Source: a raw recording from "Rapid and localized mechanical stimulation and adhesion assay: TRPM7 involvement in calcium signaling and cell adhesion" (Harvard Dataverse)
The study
The authors vibrate the gel beside human umbilical vein endothelial cells (HUVECs) with a glass probe and measure intracellular calcium. One series varies the gel coating to vary adhesion (full fibronectin with crosslinker, 5% fibronectin without crosslinker, none); another compares TRPM7 siRNA with non-targeting siRNA.

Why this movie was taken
It is one of many recordings in the coating series, not selected for what it shows. The 20 kPa polyacrylamide gel is untreated (no crosslinker, no fibronectin); no siRNA; 37 °C. Left: DIC. Right: same field, YPet/ECFP ratio of the Cameleon FRET sensor, higher meaning more calcium; log scale, blue <=1.5, cyan 2.0, green 2.7, yellow 3.7, red >=5. Brightness follows sensor fluorescence; colour in dim areas is unreliable. Widefield 40x, about 0.4 µm per pixel (inferred). 25 unevenly spaced frames: 0-120 s every 30 s (frames 1-5), a pause, then 230 and 236 s, every 10 s to 406 s, and 436 s. The stimulus falls in the pause between frames 5 and 6: per the paper, the probe is set 6 µm from the cell edge, vibrated briefly (about 207 Hz) and lifted. The vibration is not filmed and the probe position is not logged. Fluorescence is smoothed and background-subtracted; no bleach or drift correction.

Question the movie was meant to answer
Does calcium in a cell on uncoated gel change after the vibration, and if so when, where and by how much?

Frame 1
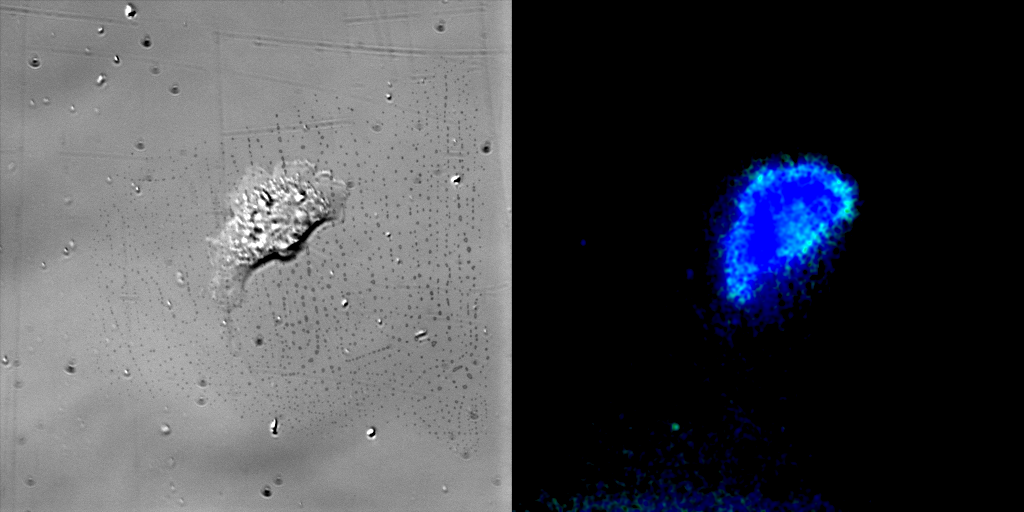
The system is a single human endothelial cell on a soft gel that offers it almost no deliberate adhesive footing. At rest, such cells keep cytosolic calcium near 100 nM, thousands of times below the medium, by pumping it out across the plasma membrane and into the endoplasmic reticulum. Opening of plasma-membrane channels, including mechanosensitive candidates such as TRPM7, or of IP3 receptors on the ER, would let it flood back in. The Cameleon sensor reports this: calcium-bound calmodulin folds onto its partner peptide, raising energy transfer from ECFP to YPet. The experiment asks whether gel vibration can still open such a pathway when adhesions, the likely route for force into the cell, are poorly supported.

Before stimulation, the cell is attached but incompletely spread. Its granular body is thick and heaped up, with a ruffled thin lamella along one side and a short tail; the opposite edge is steep and concave, probably held taut by cortical actomyosin between attachment points. Calcium appears to be at baseline, with a median ratio near 1.6 in the body and values nearer 2 along the rim and in one interior patch. About a third of the body sits at or below 1.5, the lowest value displayed, so small calcium changes there would be hidden. The rim is thin and dim, so its higher ratio need not mean higher local calcium.

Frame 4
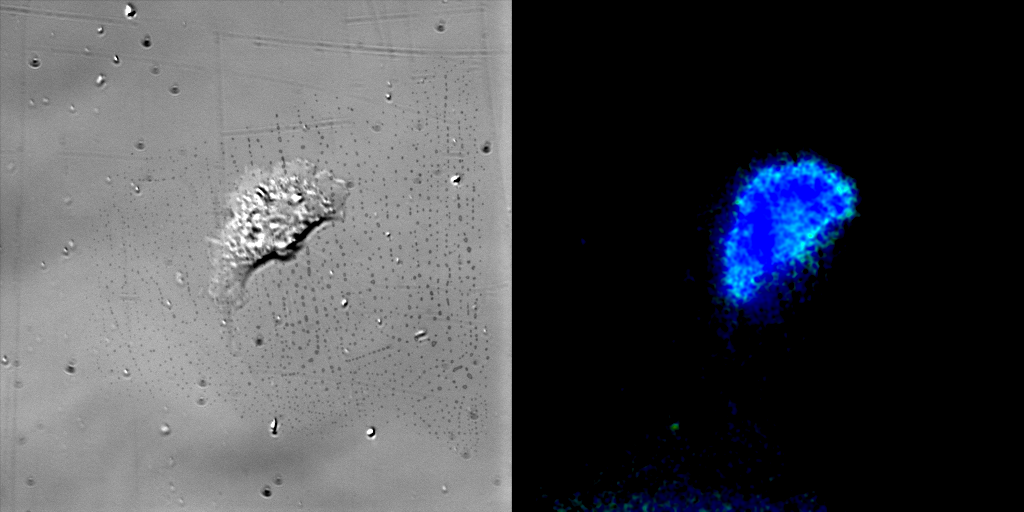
The cell is holding its calcium at rest. By the acquisition schedule this is the fourth pre-stimulus frame, at about 90 s rather than 54 s, so nothing has yet been done to the gel. Entry and leak appear balanced by export and ER uptake: ratios stay near 1.5 to 2, with no spike or travelling wave, although samples 30 s apart could miss a brief one. The patch beside the steep concave edge looks slightly broader and higher now, but the shift is close to the frame-to-frame flicker and is not convincing as a local release event.

The low band through the body and the higher rim persist in the same places. Such stability suggests fixed differences in thickness, sensor distribution or background rather than calcium signalling, since free cytosolic gradients would normally dissipate within seconds. The outline holds, while granules in the body shift slightly, probably by organelle transport. The cell is therefore neither spreading nor detaching appreciably, giving a steady reference for the later stimulus.

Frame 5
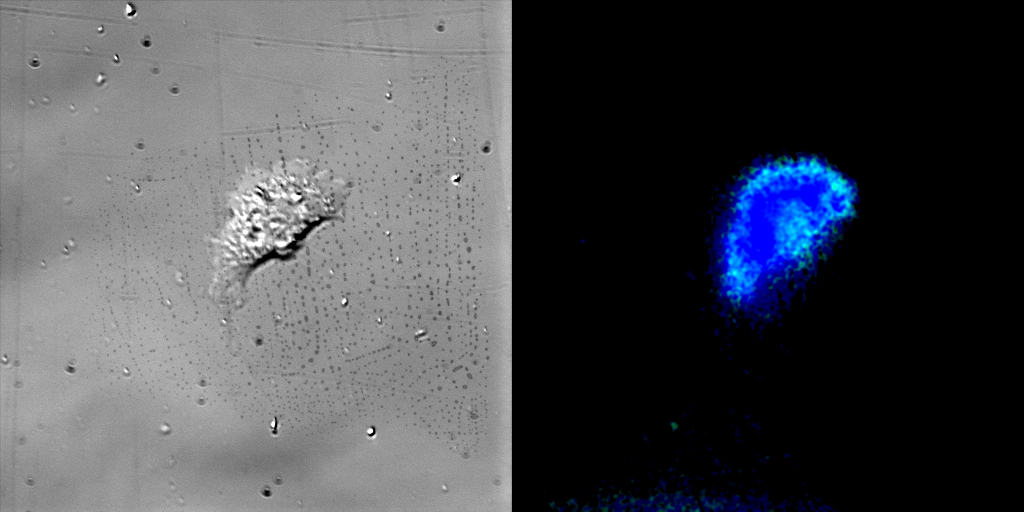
The cell reaches the end of its unstimulated period with calcium still at rest. By the acquisition schedule this is the fifth frame, at 120 s, the last before the vibration. The body's median ratio has drifted only from about 1.60 to 1.63, so pumping and ER uptake still appear to match leak, with no spike in any sampled frame. A drift this small while sensor brightness slowly falls could come from bleaching alone.

The patch beside the concave edge has persisted but not spread, which weakens the idea of local calcium release: released calcium should diffuse away or be pumped out well within 30 s. It more likely marks a structural difference, perhaps the nuclear region or a change in thickness, though DIC does not resolve which.

The cell keeps its lamella and tail, but it is not quite still: the tailward and middle parts of the steep edge have crept inward by roughly 0.4 to 0.8 µm since 0 s. Slow contraction or migration is therefore probably under way before any stimulus. A later rise well above 2 across the body would stand out from this baseline.

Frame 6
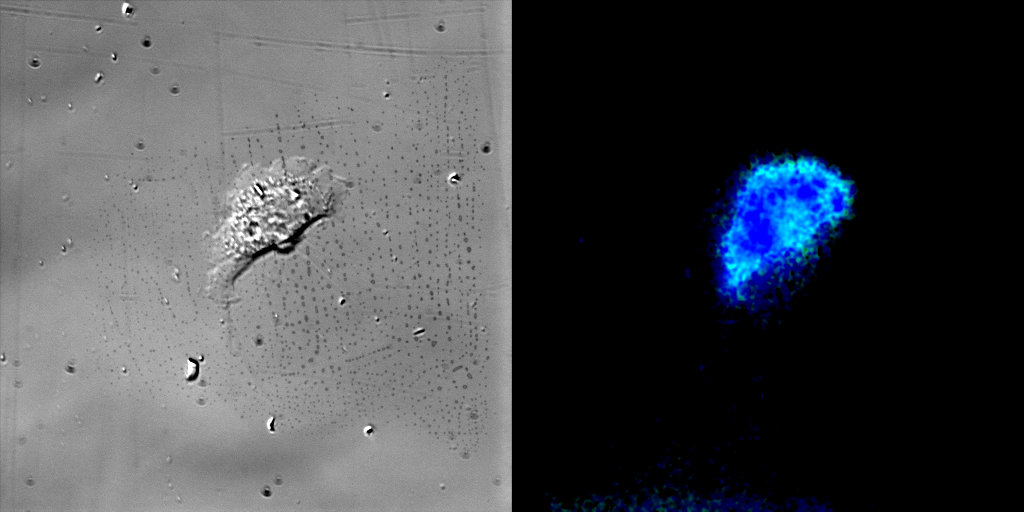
The cell comes through the vibration still attached, with only a small rise in ratio in this first post-stimulus frame. By the acquisition schedule this is 230 s, after the 110 s unfilmed pause. The body's median ratio is about 1.70 against 1.60 to 1.63 before, roughly 5% higher and more than the earlier drift predicts. It is spread over much of the body, and the continuous low band breaks up as parts of it lift off the display floor. A slight calcium rise could do this, but the granular body has also rearranged and come into sharper focus. The earlier study of this assay counted changes within 10% as no response [PMC3203865].

Either few channels opened or pumping had cleared a brief influx. Two other cells on uncoated gel in this series still show obvious rises in their first two post-stimulus frames, so an equally long transient should have been caught here.

The tail has narrowed, its concave side drawing in by about 3 µm, and the tailward half of the steep edge has moved in by about 1.3 µm relative to particles on the gel; the other end of that edge has not moved. Cortical actomyosin is probably pulling the weakly held margin inward. The inward creep before the stimulus means vibration need not be the cause.

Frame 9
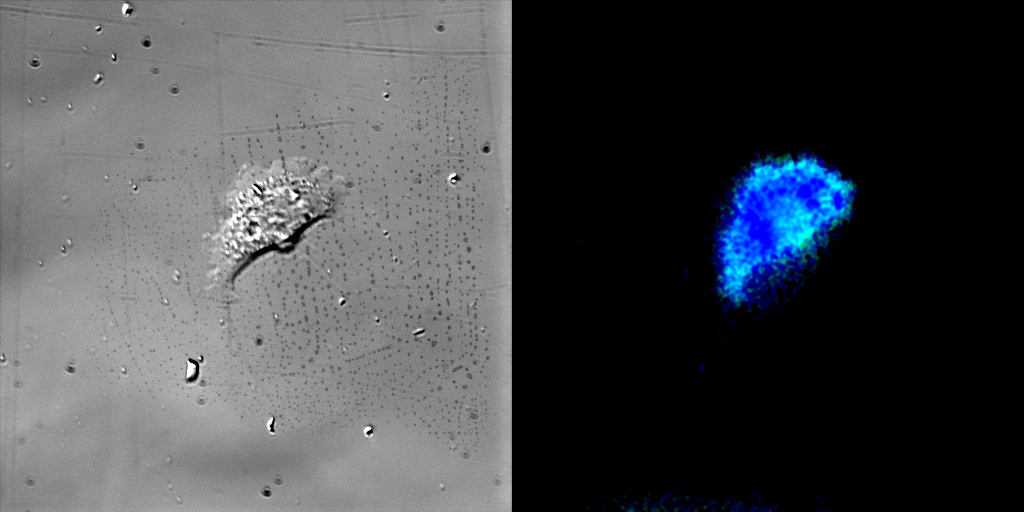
The cell is holding a level slightly above its pre-stimulus rest. By the acquisition schedule this frame is at about 256 s, 26 s after the first post-stimulus frame. The body's median Cameleon ratio stays at about 1.70 in all four samples, with no wave and no steady climb or decay. The offset of roughly 5% therefore is not the falling tail of a large transient, which in another cell on uncoated gel drops from near 3.9 to below 2 within about 20 s. A shorter influx cleared during the unfilmed pause remains possible, as does no channel opening at all.

The separate low regions remain in nearly the same places. A persistent level with a fixed pattern fits altered thickness, organelle position or focus, although a small, steady rise in resting calcium would look the same. The margin beside the steep edge looks slightly higher, near 2, but this is too small to call local entry.

The tailward half of the steep edge creeps inward by about another 0.5 µm, so retraction is slowing rather than over. The other end of that edge holds and the thin lamella makes only small edge adjustments.

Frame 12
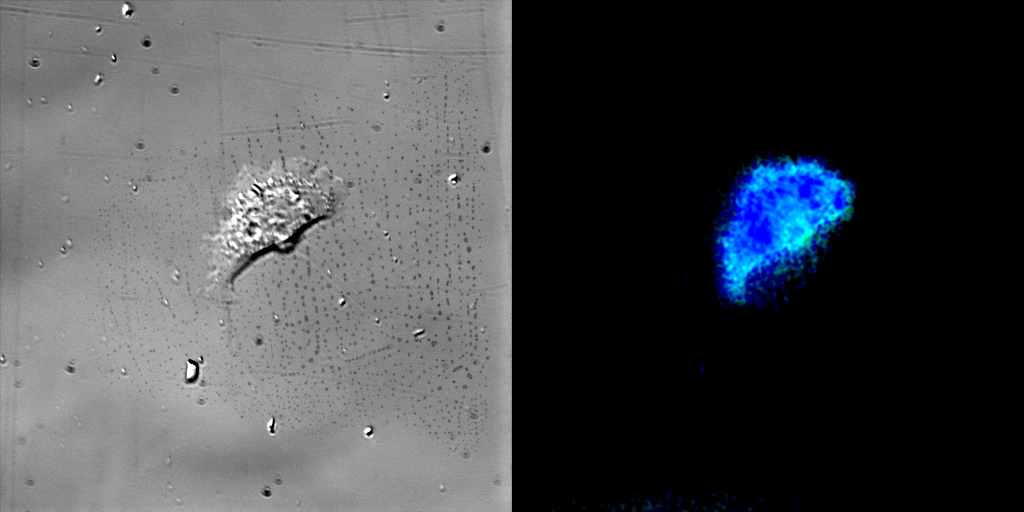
The cell is still holding a steady calcium level, by the acquisition schedule at about 286 s, 56 s after the first post-stimulus frame. Its median Cameleon ratio stays near 1.70 in all three new samples, about 5% above the pre-stimulus value, with no wave, climb or decay. A slow response, such as store emptying followed by sustained entry, looks less likely, at least at a size this display would show. A short influx cleared during the pause remains untested.

Just inside the steep edge, a small region stays slightly above 2, up from about 1.8 in the first post-stimulus frame, without spreading. Sensor signal there is reasonably strong but falling as the cell margin shifts, so a thinner or differently focused edge can explain it as well as weak local entry. Brief specks at the end of the cell away from the tail lie partly in dimmer signal and do not repeat in one place.

The steep edge is now nearly still and the granules barely move. Most of the drawing-in therefore happened in the unfilmed interval, with a short slow continuation afterwards, but that timing alone cannot tie it to the vibration.

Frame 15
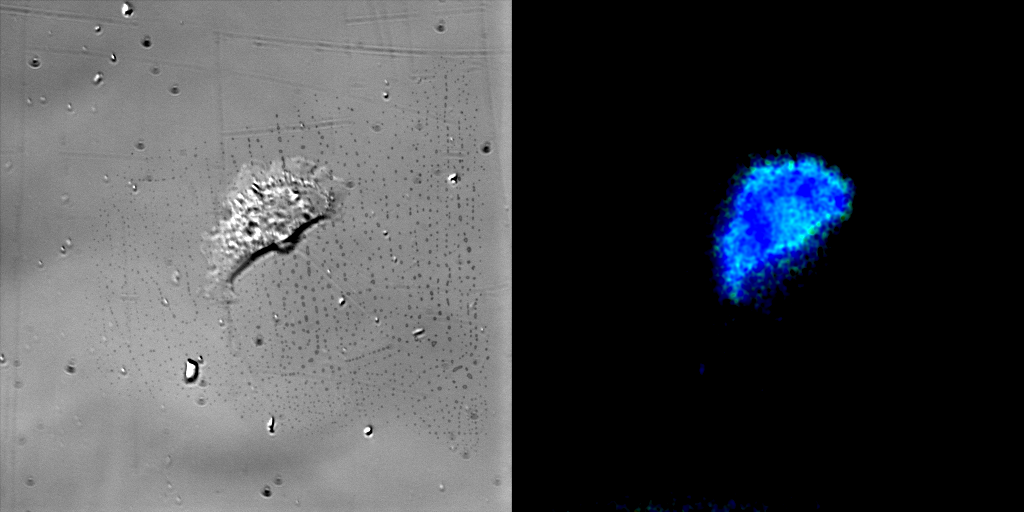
The cell is still holding a steady calcium level, by the acquisition schedule at about 316 s, 86 s after the first post-stimulus frame. Its median Cameleon ratio stays at about 1.69 to 1.71 in all three new samples, still some 5% above the pre-stimulus value. The two low regions and the higher patch between them, beside the steep edge, keep their places, while specks at the margin and tail come and go without spreading. Leak and removal therefore still appear balanced, with no late wave or oscillation.

This flat record could reflect poor force transfer through sparse adhesions, but lack of coating alone does not predict it: two of three other uncoated cells in this series respond clearly. A brief influx could have been cleared in the pause, and without a large calcium rise in the movie so far, this cell's sensor has not been shown to respond.

The steep edge, tail and lamella also hold position, with only slight granule shifts, so contractile pull and the remaining attachments are probably now balanced.

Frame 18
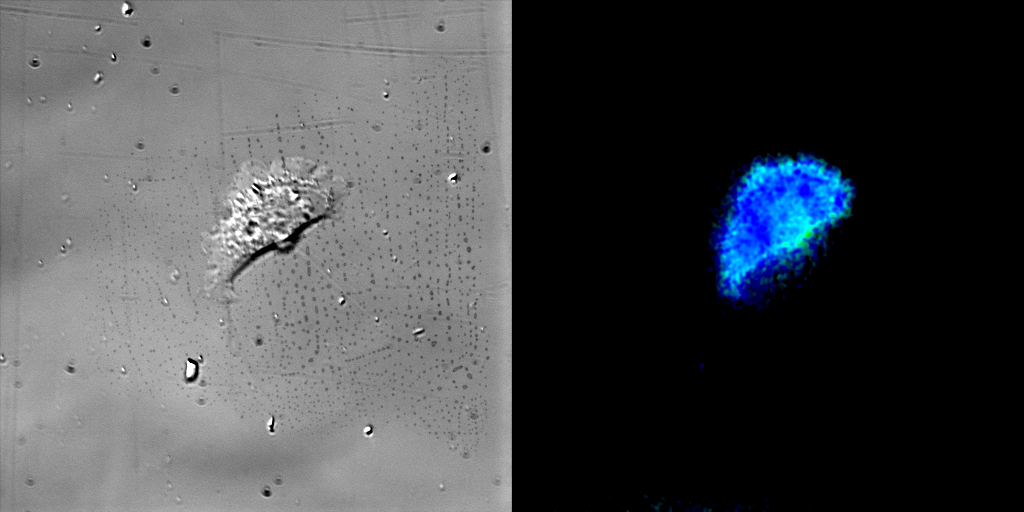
The cell as a whole is still holding calcium close to its post-stimulus level, by the acquisition schedule at about 346 s, 116 s after the first post-stimulus frame. Its median Cameleon ratio edges from about 1.70 to 1.72 or 1.73 in the three new samples, a change close to flicker, and the low regions keep their places.

The strip just inside the steep edge is less easily dismissed than before: a small spot reaching 2.5 to 2.8 appears at the same place in the first and third samples, and is weaker in the second. Sensor signal there is fairly bright, so noise in dim pixels is not a sufficient explanation. Weak entry or release is possible, but calcium entering for 20 s or more should spread inward, and the neighbouring cytoplasm hardly changes. A slight change in thickness or focus where sensor signal falls off steeply is at least as likely.

The lamella opposite keeps the scalloped lobes it had in the first post-stimulus frame, and the steep edge and tail hold. Contractile pull and attachment remain balanced, without a cell-wide response.

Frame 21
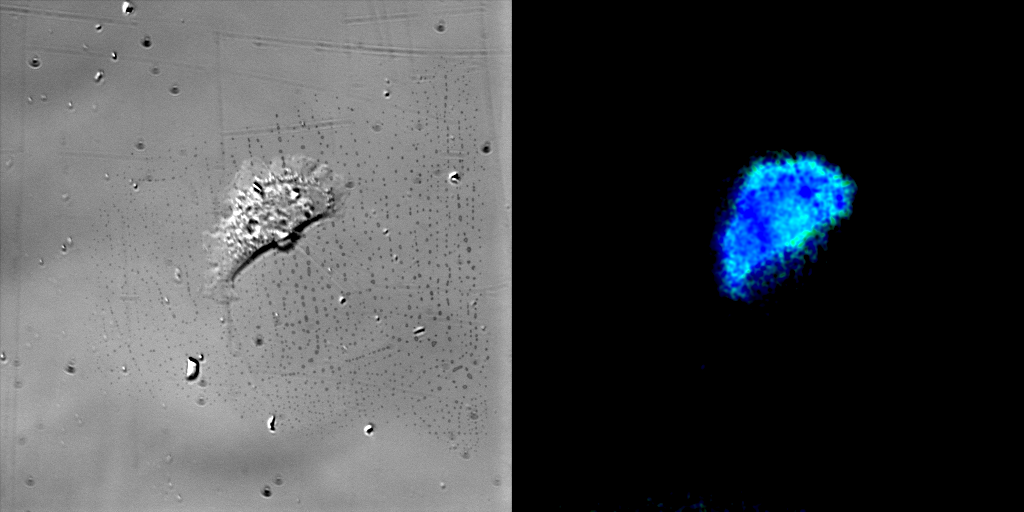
The cell's calcium reading is edging upward but remains near rest, by the acquisition schedule at about 376 s, 146 s after the first post-stimulus frame. Its median Cameleon ratio is about 1.73, 1.76 and 1.74 in the three new samples, against about 1.70 for the first 90 s after imaging resumed. A drift of some 2% with no wavefront or oscillation could be a small imbalance between leak and removal, but uncorrected bleaching would produce the same slow change.

The spot just inside the steep edge fades in the first sample, returns at the same place with slight broadening in the second and shrinks again in the third. The rest of the body is also marginally higher in the second sample, so this is not a purely local flicker, but it reverses within 10 s and no inward spread is resolved. Its fixed place in fairly strong sensor signal favours a structural offset or weak local entry over random noise.

The steep edge and tail hold, and the lamella keeps its scalloped lobes. The sparse attachments are therefore still bearing the cell's contractile pull, without further visible retraction or marked spreading.

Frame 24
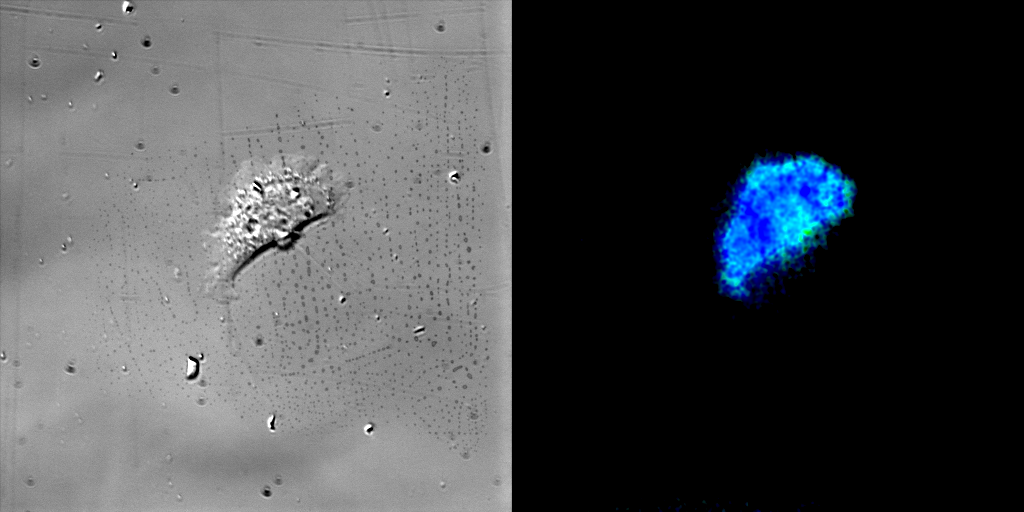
The cell holds the slightly raised reading, by the acquisition schedule at about 406 s, 176 s after the first post-stimulus frame. Its median Cameleon ratio is about 1.74 to 1.75 in all three new samples, some 2 to 3% above the first post-stimulus samples and 8% above the pre-stimulus mean; the low regions have faded but persist. Nearly three minutes without a wave or a cell-wide rise beyond this slow creep make a large delayed response unlikely within the filmed period, but leave a transient in the pause untested.

The spot just inside the steep edge is present in all three samples at the same place, with peaks of about 2.4 to 2.7 in fairly strong sensor signal. In the second sample, similar specks appear around much of the rim, then mostly fade. Those scattered specks fit noise in weak signal, but the fixed spot does not; a thinner edge or weak local entry could each cause it.

The steep edge, tail and scalloped lamella hold to within about half a micrometre, so attachment and contractile pull still appear balanced.

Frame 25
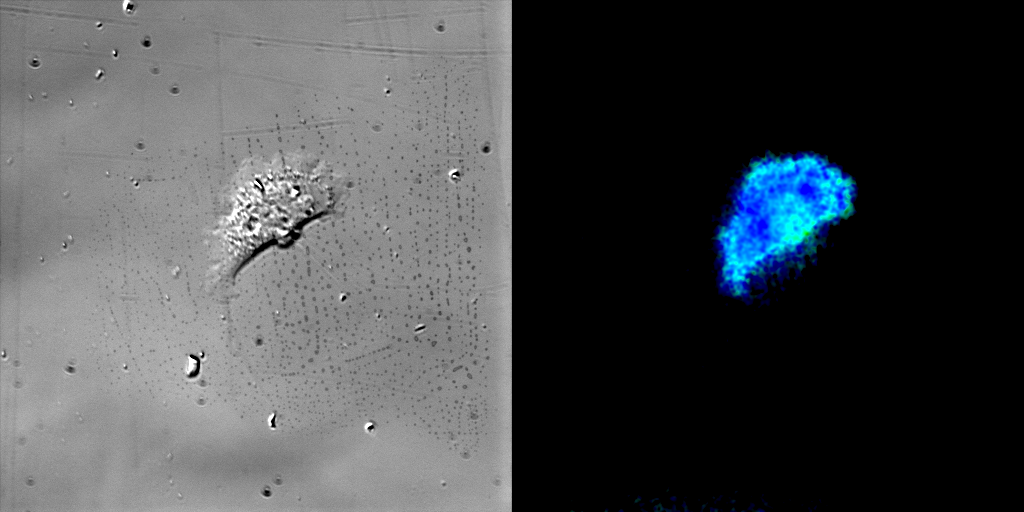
The cell ends the recording at 436 s, 206 s after the first post-stimulus frame, with a small upward shift in its calcium reading and no large response. Its median Cameleon ratio is about 1.78, against 1.74 to 1.75 in the previous three samples, 1.70 at 230 s and 1.60 at 0 s. This last step is one sample after a 30 s gap, but it continues a slow rise already visible over the preceding 100 s. The late rise is clearer in the body, including the low regions, than along the lamella. A small rise in resting calcium could do this; so could bleaching, a shift in focus or the fading background around the cell, none of which is corrected for.

The recurrent spot near 2.7 beside the steep edge remains without spreading, still no firm case for local entry. The steep edge and tail hold.

No large calcium response is therefore seen in the filmed periods. Poor force transfer through sparse adhesions could explain that, but two of three other uncoated cells in this series do respond. A brief transient in the pause, or an unresponsive sensor, also remains possible; one cell cannot isolate the effect of coating.

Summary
A resting endothelial cell keeps cytosolic calcium low by pumping it out and into the ER, and force-opened channels could let it back in. By the acquisition schedule, the median Cameleon ratio stays at 1.60 to 1.63 from 0 to 120 s, implying that leak and removal balance; part of the body lies at the display floor of 1.5. At 230 s, the first frame after the unfilmed vibration, the cell is still attached and the ratio is about 1.70. The continuous low band has broken up, the granular body has rearranged, the tail has narrowed by about 3 µm on its concave side and the tailward half of the steep edge has drawn in by about 1.3 µm, probably by actomyosin pulling on weakly held margins.

From 230 to 326 s the ratio stays near 1.70. It then creeps to about 1.74 at 406 s and 1.78 at 436 s, with no wave. This could be a small calcium rise, but uncorrected bleaching, focus, thickness or fading background could also produce it. From 326 s a small spot near 2.7 recurs just inside the steep edge. That edge creeps in by another 0.5 µm or so near the tail by 276 s, then largely holds; the opposite lamella keeps its scalloped lobes.

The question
The movie answers this partly. No large calcium change is seen in the five frames before vibration (0 to 120 s) or the twenty after it (230 to 436 s). There is a small upward step of about 5% across the pause, more than the earlier drift predicts and spread over much of the body, then a slow rise to about 10% above the pre-stimulus mean. The step coincides with a change in shape and focus, so it cannot be assigned to the vibration; the earlier study of this assay counted changes within 10% as no response [PMC3203865].

A transient within the 110 s pause could have been missed, but two other uncoated cells in this series show strong rises in their first two post-stimulus frames, one across the whole cell to near 3.9 and one mainly at one side, so a comparable response should have been caught if imaging resumed as promptly here. A third uncoated cell gives no sustained rise. Lack of coating therefore does not by itself abolish the response, and this cell's silence could come from its own weak attachment, probe placement or an unresponsive sensor.

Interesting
1. The tail and the tailward half of the steep edge retract across the pause, then slow and largely hold, while the other end of that edge stays put. The same edge was already creeping inward before the stimulus. Vibration might have released weak attachments, or the cell might simply have been migrating. The retraction is fairly certain, its cause unknown. Continuous filming with sham-probe controls and a myosin inhibitor would test this.

2. The step in ratio accompanies the retraction. A small calcium rise could drive contraction through myosin light-chain kinase, retraction could open tension-sensitive channels, or the thicker, reshaped body could merely read differently. I am fairly sure of the step and unsure that it is calcium. A calcium-insensitive control sensor imaged through the same pause would separate these.

3. A spot near 2.7 recurs at one fixed place just inside the steep edge, in fairly strong sensor signal, so random noise in dim pixels is not enough to explain it. It could mark weak calcium entry at a tense margin or a thinning edge. Faster confocal imaging, calcium-free medium and a final ionophore calibration would test this, and also the slow whole-cell shift.

